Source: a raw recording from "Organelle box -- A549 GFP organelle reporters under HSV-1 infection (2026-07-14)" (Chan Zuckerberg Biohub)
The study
Live A549 human lung adenocarcinoma cells, each well carrying one GFP-tagged organelle marker, are left uninfected or infected with mCherry-tagged herpes simplex virus 1 (HSV-1) at MOI 3 and imaged on a spinning-disk confocal every 3 h.

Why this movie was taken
It is one field of an infected well (D1) from a collection covering several organelle markers; nobody chose it for what it shows, and it may be uneventful. Top left: GFP-tagged NCLN, an endoplasmic reticulum marker (archive's maximum projection, which may not span the whole cell depth). Top right: label-free phase, one plane, reconstructed from brightfield. Bottom left: the virus's mCherry, which fills infected cells, one plane. Bottom right: Hoechst (DNA), one plane. Six frames, at 0, 3, 6, 9, 12 and 15 h after virus was added; 0.351 µm per pixel. Fluorescence is reduced in size, with gamma 0.7 and fixed contrast; the brightest parts can saturate. Bleaching, drift and focus are uncorrected. Cells can move, divide or detach unseen between frames. Companion movies show this marker in infected wells C1 and D1 and uninfected wells A1 and B1; fields of one well may overlap and are not independent replicates.

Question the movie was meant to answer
Do the ER reporter, cell shape, nuclei and viral mCherry signal change over 15 h after virus addition, and if so when and in which cells?

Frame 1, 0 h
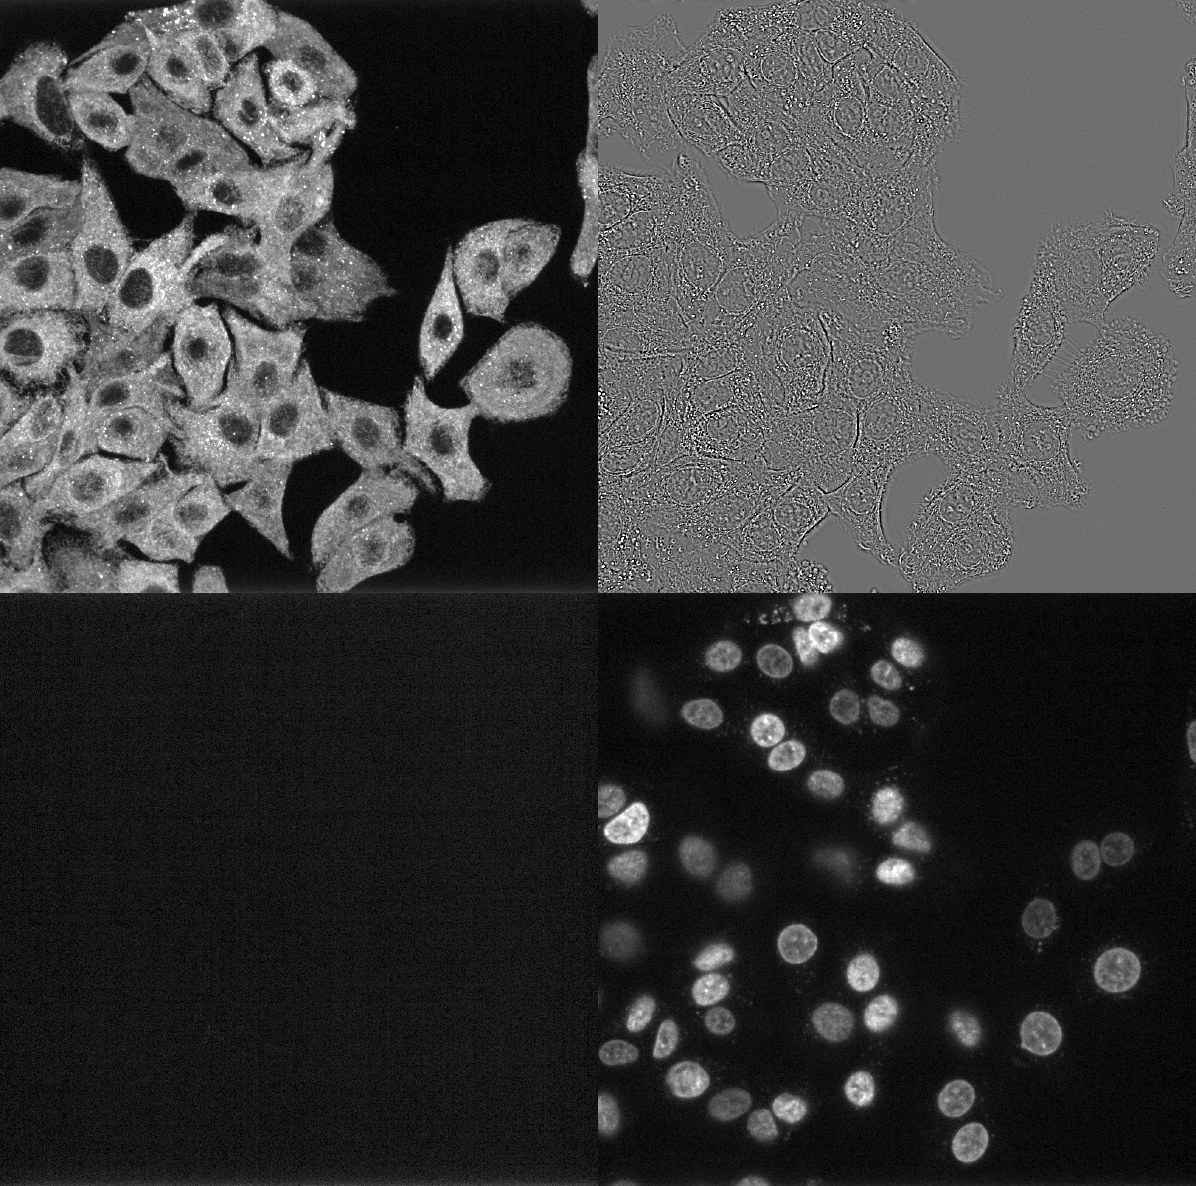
These A549 cells are lung epithelial cells growing as a cohesive sheet with open borders. Their tagged protein, NCLN (nicalin), sits in the ER membrane, where other work places it in a translocon-associated complex that helps multipass membrane proteins insert and fold. HSV-1 depends on this compartment: its genome enters the nucleus, is transcribed and replicated there, and its glycoproteins are made on the ER. New capsids bud through the inner nuclear membrane, which is continuous with the ER. The experiment asks whether ER, nucleus and cell shape change as viral gene expression, reported by mCherry, rises.

At 0 h the cells look uninfected. No mCherry rises above background, as expected before viral genes have been expressed, so this cannot show which cells have taken up virus. NCLN fills the cytoplasm out to the cell margins and leaves the nuclei dark, as a spread ER network should. Small bright puncta dot many cells; they may be dense ER patches, or reporter in vesicles or lysosomes. Cells are flat and attached, some tapering into points at the free edge. Most nuclei are smooth ovals with textured chromatin; the blurred ones probably lie outside the Hoechst plane. Expression differs modestly between cells, so each is best compared with itself.

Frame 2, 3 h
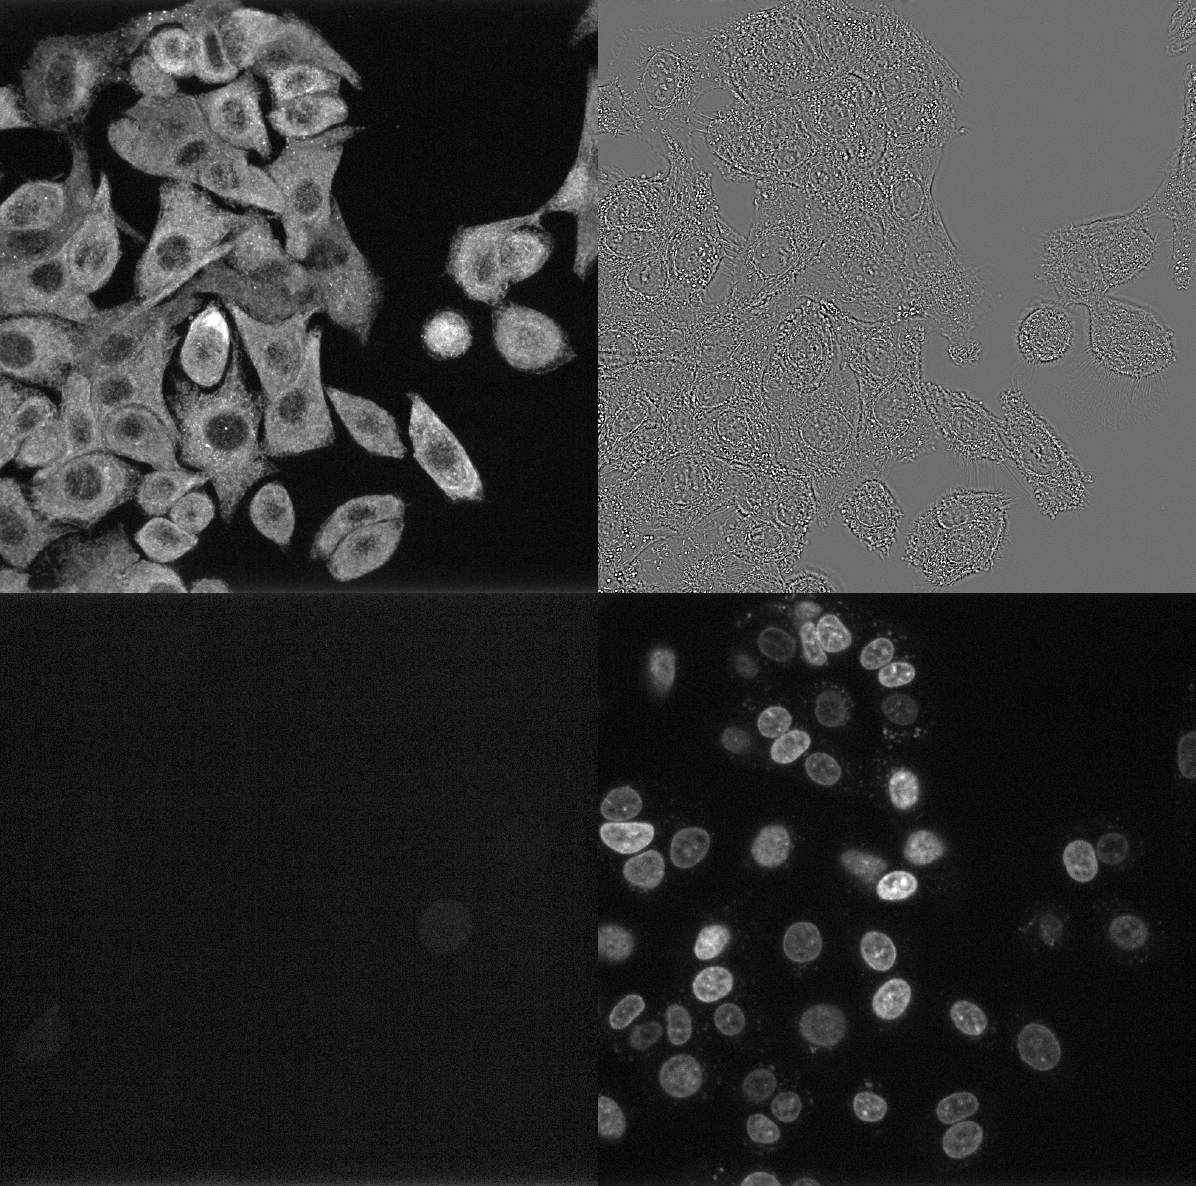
Viral gene expression is just becoming detectable. Faint mCherry now fills two cells: an isolated cell, probably the earlier spindle, that has rounded into a small sphere, and one within the sheet at its left. A third, in the small group beside the sphere, is barely above background. Early viral proteins can appear within hours of HSV-1 entry, but fluorophore maturation delays the signal, so dark cells may also be infected.

Contraction is much wider than the reporter signal. Many cells have pulled in their margins, opening gaps in the sheet, and a broad cell at the free edge is now a compact oval fringed by fine processes, probably retraction fibres. The NCLN-covered area falls by about a tenth, whereas uninfected fields spread by 6 to 13% over the same 3 h. Handling shared with those wells is therefore an unlikely cause; early infection or something in the inoculum is more likely, through weakened adhesion or actomyosin tension.

NCLN still surrounds nuclei, but its puncta are fewer and nuclear shadows shallower, probably partly because thicker cells project more ER over the nucleus. One mCherry-dark cell has dense NCLN at one pole, suggesting local ER crowding. Most nuclei remain smooth ovals; the rounded cell's is small and dim, possibly out of plane.

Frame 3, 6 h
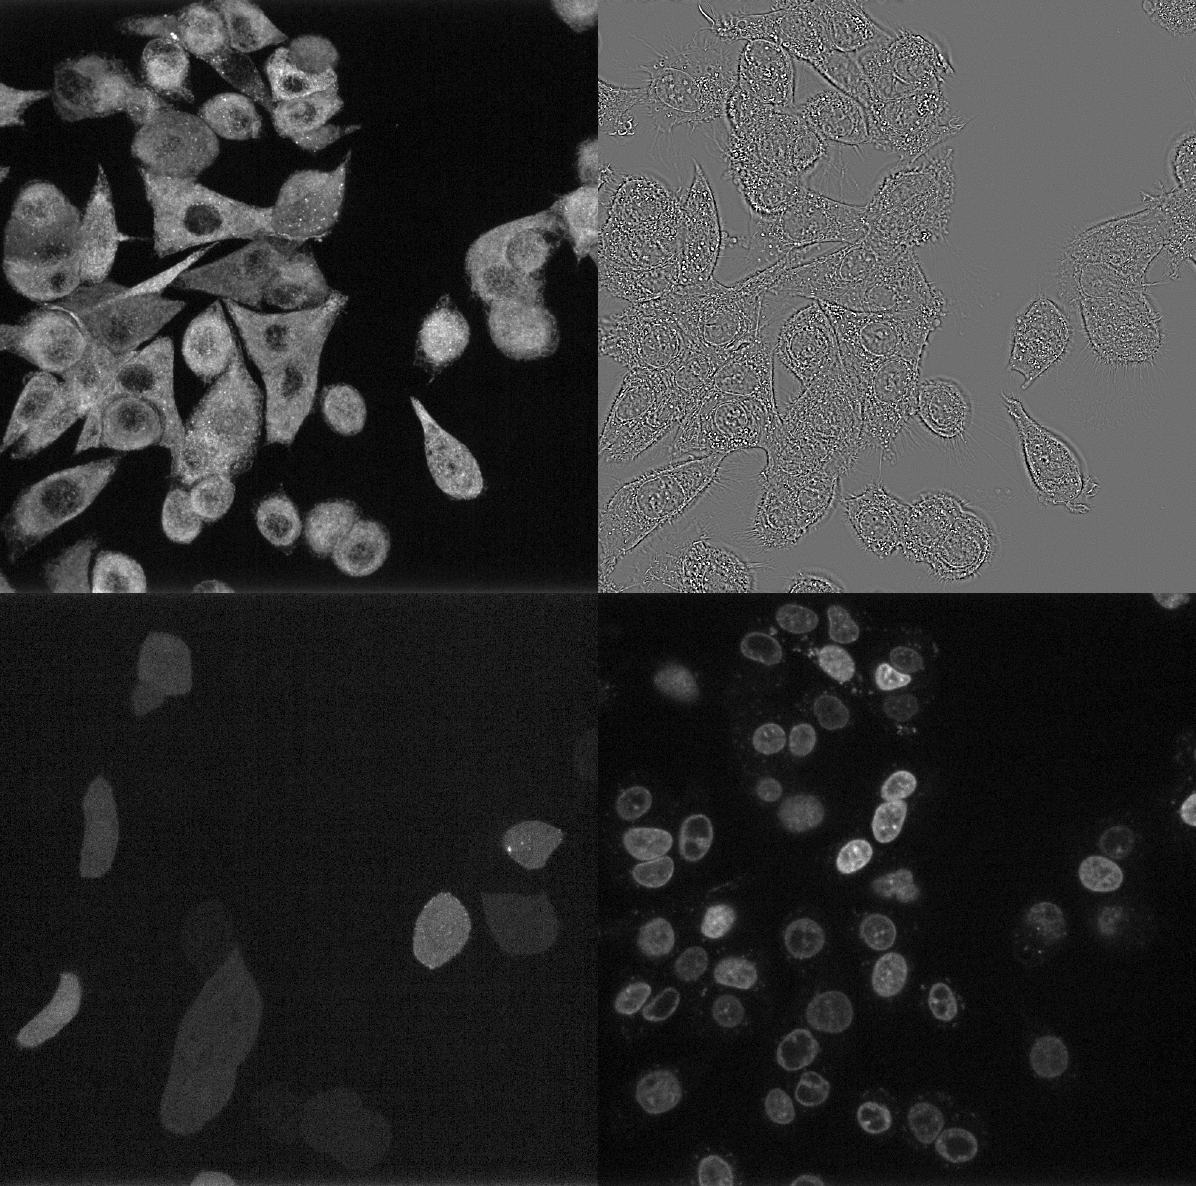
HSV-1 gene expression is spreading unevenly through the field. About fourteen cells now show mCherry, and the two that led at 3 h are among the brightest. The rest probably started later or received fewer genomes; in other HSV-1 work with an mCherry reporter, onset varied by more than 3 h between cells infected together (PMC5671993), so spread need not be invoked yet.

Several nuclei, mostly in mCherry-positive cells, now have Hoechst-poor interiors with DNA pushed to the rim or into bands. Viral replication compartments are known to displace chromatin this way (PMC6832731). A small oval beside the sheet shows the same hollow nucleus while its mCherry is still indistinguishable from background, so some dark cells are probably infected too, though focus or enlarged nucleoli could contribute.

Contraction continues in positive and dark cells: gaps widen, and the mCherry-dark spindle becomes a teardrop. Rounding is not always terminal, since the early positive sphere has partly re-spread into an oval. Its nucleus now looks larger, supporting a focus effect at 3 h.

The ER is redistributed but not lost. The NCLN-dense pole has dispersed, and that cell is now faintly mCherry-positive. NCLN covers more of the nucleus in several compact cells, probably largely because they are thicker.

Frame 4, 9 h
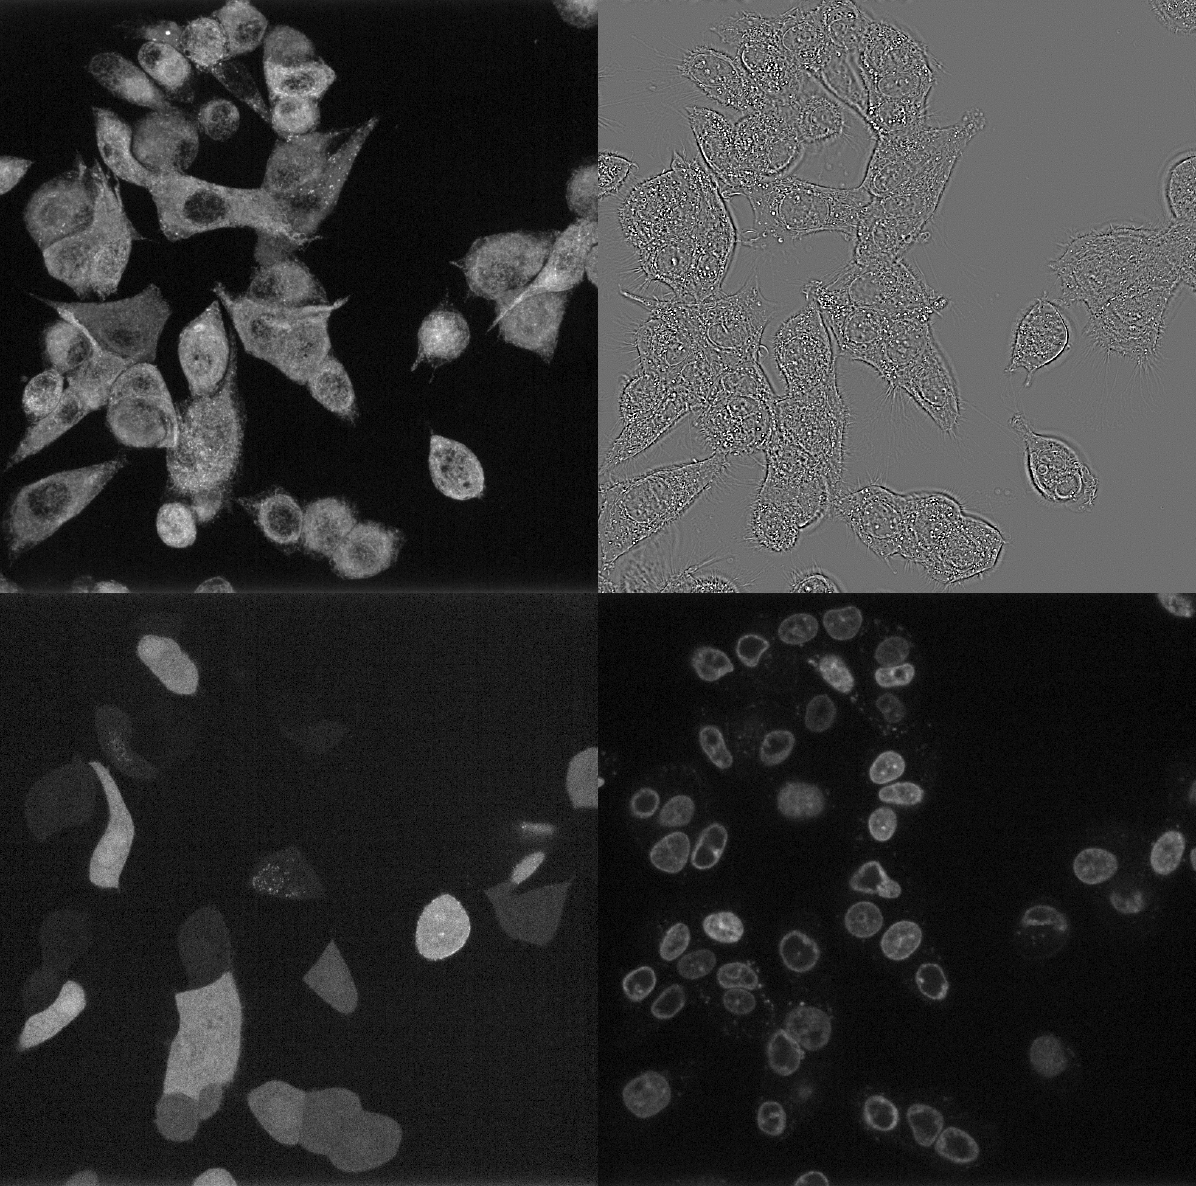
HSV-1 gene expression is now accelerating and reaching more cells. Early mCherry-positive cells have brightened, the lower cluster has risen from barely detectable to clear, and a little over twenty cells are positive. The oval beside the sheet, mCherry-dark at 6 h, is now clearly positive; its nucleus was already hollow then, so it was probably infected before its reporter showed. Other late risers could be slow primary infections or early spread.

Rim-bound Hoechst with a poor interior is more common, especially in positive cells of the lower cluster, and the early positive oval has DNA in a band. This fits growing replication compartments displacing chromatin, although Hoechst does not show viral DNA directly. In one faintly positive cell mid-field, fine mCherry speckles lie inside the ring of displaced DNA, suggesting that some of the tagged protein gathers in the nucleus.

Cell shape follows mCherry only loosely. The sheet has split further, but the positive cell at its left is longer, not rounder. The dark teardrop has shortened, with NCLN-free holes and a round inclusion in phase, probably vacuoles. Other dark cells stay flat, with clear nuclear shadows.

NCLN persists in strongly positive cells, so the ER is still present, without consistent collapse or fragmentation at this resolution.

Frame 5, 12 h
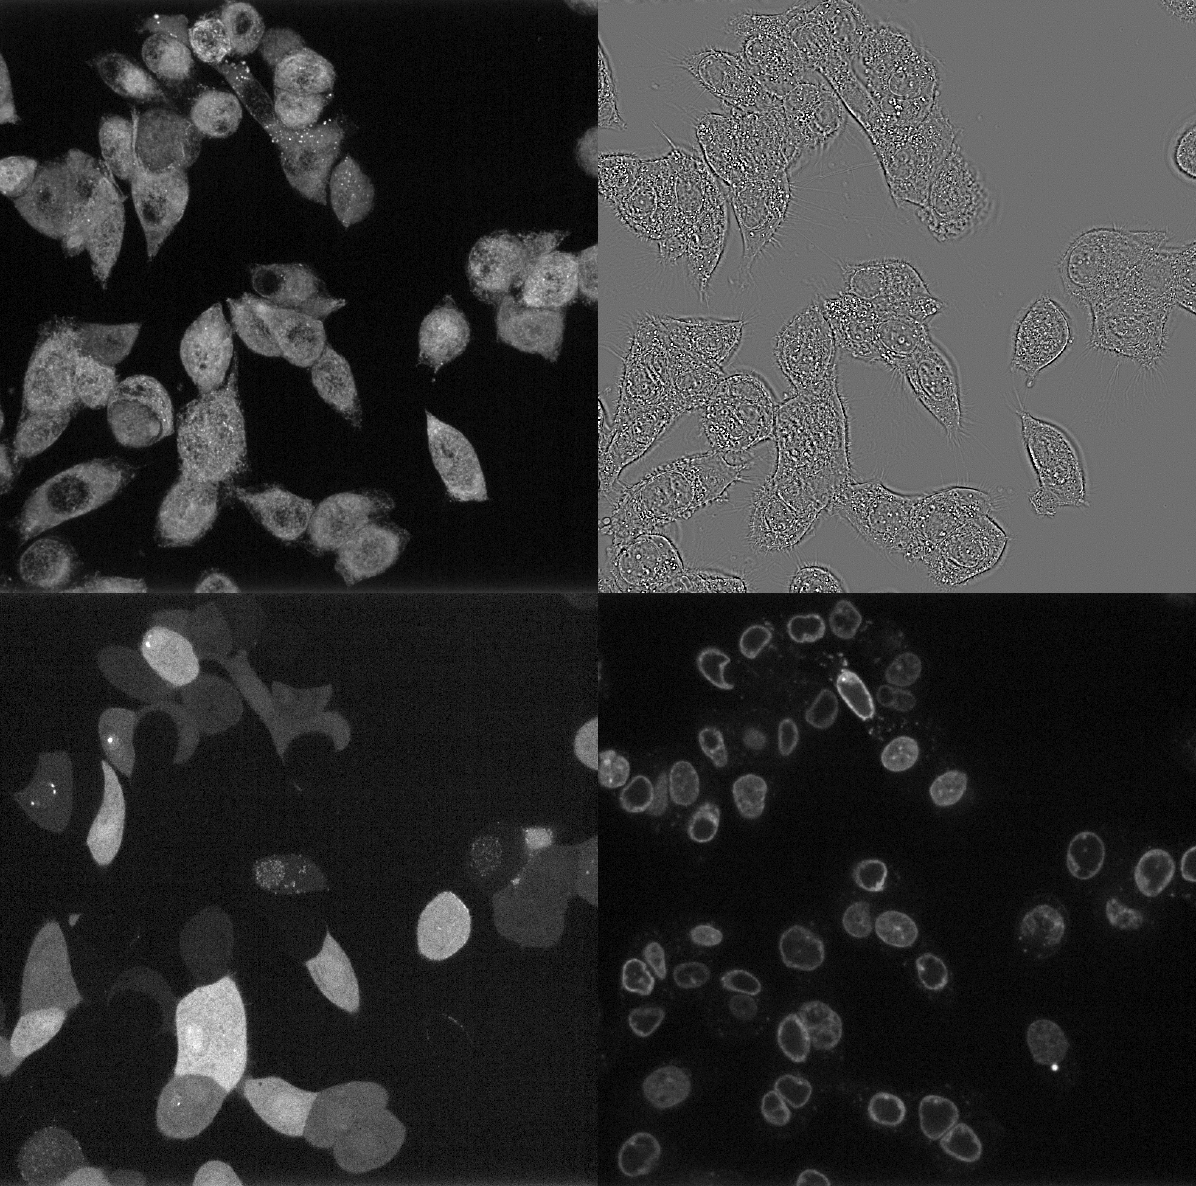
HSV-1 gene expression now extends through most of the field, with nearly thirty cells mCherry-positive. Much of the upper sheet has become faintly positive, while cells at the left and in the lower cluster brighten further. Neighbours still differ sharply: some positive cells curve as crescents around dark ones. This staggering fits unequal primary infection, secondary spread or both.

Chromatin margination spreads into the upper sheet, including a strikingly empty, rim-bright elongated nucleus in a faintly positive cell. At the right, another nucleus changes from filled to ring-like as fine mCherry speckles fill its interior, consistent with an expanding replication compartment. Speckles also fill the mid-field nucleus, and compact spots touch the DNA rim in a cell at the upper left, so many spots are probably nuclear assemblies; a few lie in the cytoplasm.

The sheet divides as a broad, apparently mCherry-dark bridging cell retracts into a tapered form, so contraction still does not require detectable reporter. The dark teardrop instead lengthens and loses most of its NCLN-free holes, so its vacuolation was not a terminal change. A dotted line of mCherry now edges part of its surface while its interior stays dark, perhaps virus particles or debris stuck to the outside.

NCLN looks more granular in the large positive cell of the lower cluster, suggesting local ER reorganization, but remains abundant throughout.

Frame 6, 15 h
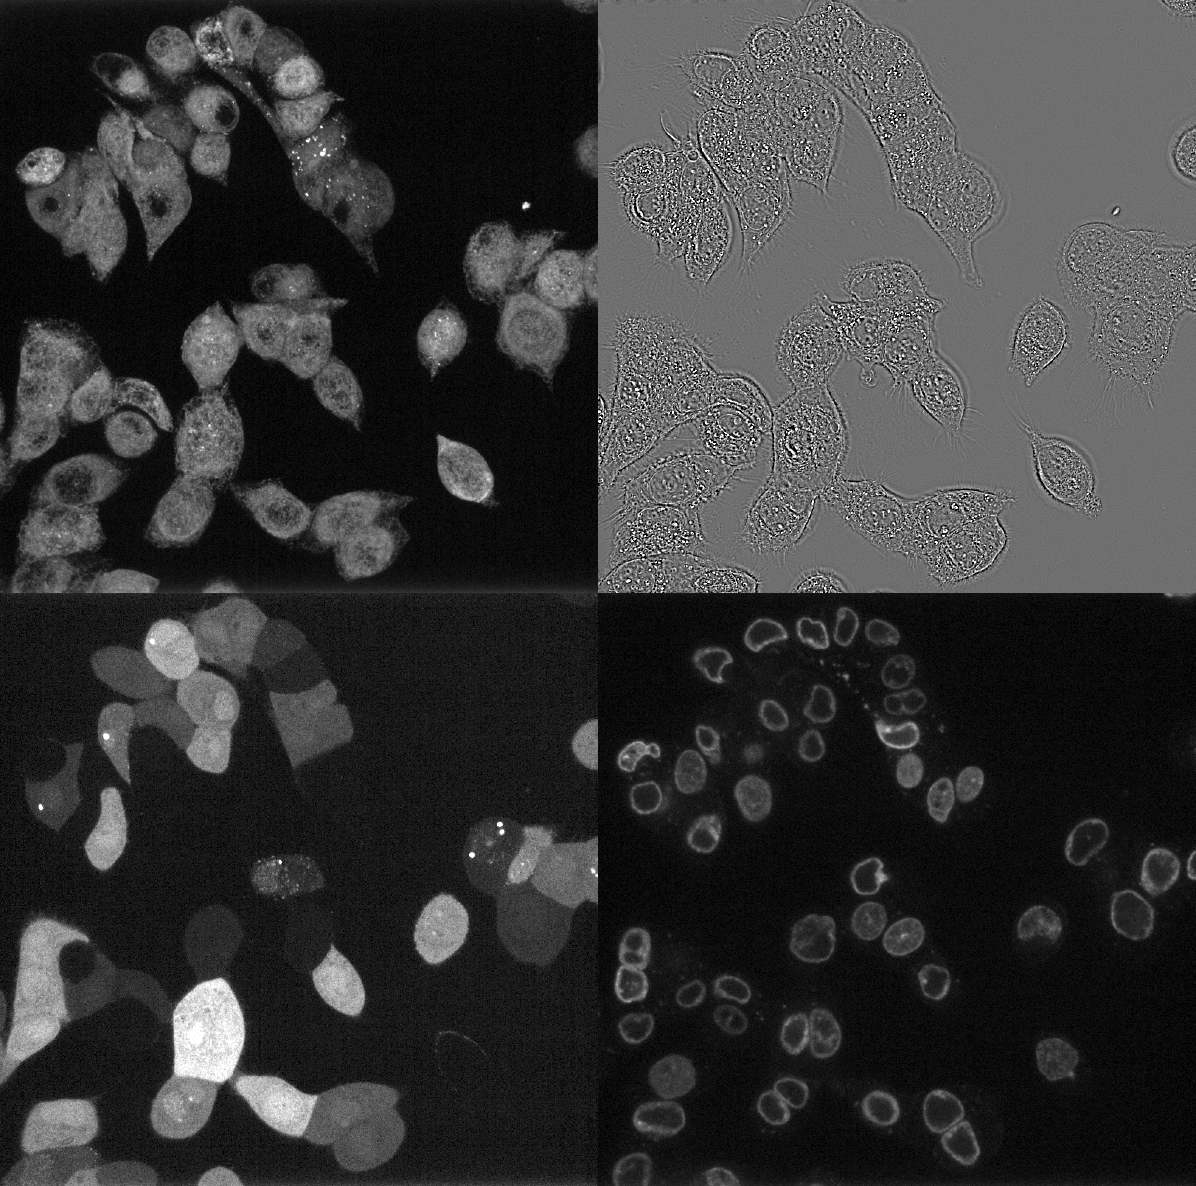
HSV-1 gene expression is both deepening and still spreading. Strongly bright cells roughly double, mostly at the left and in the upper sheet, and about eight more cells cross the detection limit, so about three quarters of the nuclei now lie in positive cells. In one upper-sheet cell mCherry is enriched over the NCLN-poor nucleus. A faintly positive cell at the right replaces its fine nuclear speckles with a few large spots, several just inside the DNA rim, as if nuclear assemblies had coalesced.

Rim-bound DNA now marks about two thirds of positive nuclei but few dark ones, fitting persistent replication compartments. The cell with the empty, elongated nucleus has apparently shortened, its nucleus now compact and indented. The free teardrop and large oval at the lower left keep mCherry-dark interiors and filled nuclei, so they may be uninfected or delayed; mCherry dots still outline the teardrop's surface. The link is imperfect: at the upper left, a small dark cell has a lobed, rim-bright nucleus and dense, patchy NCLN, suggesting early infection or unrelated stress.

NCLN becomes patchier or crescent-shaped in some cells but persists even in the brightest, at levels similar to those in dark cells. By 15 h, nuclear reorganization is clearer than ER loss, and widespread detachment is not evident.

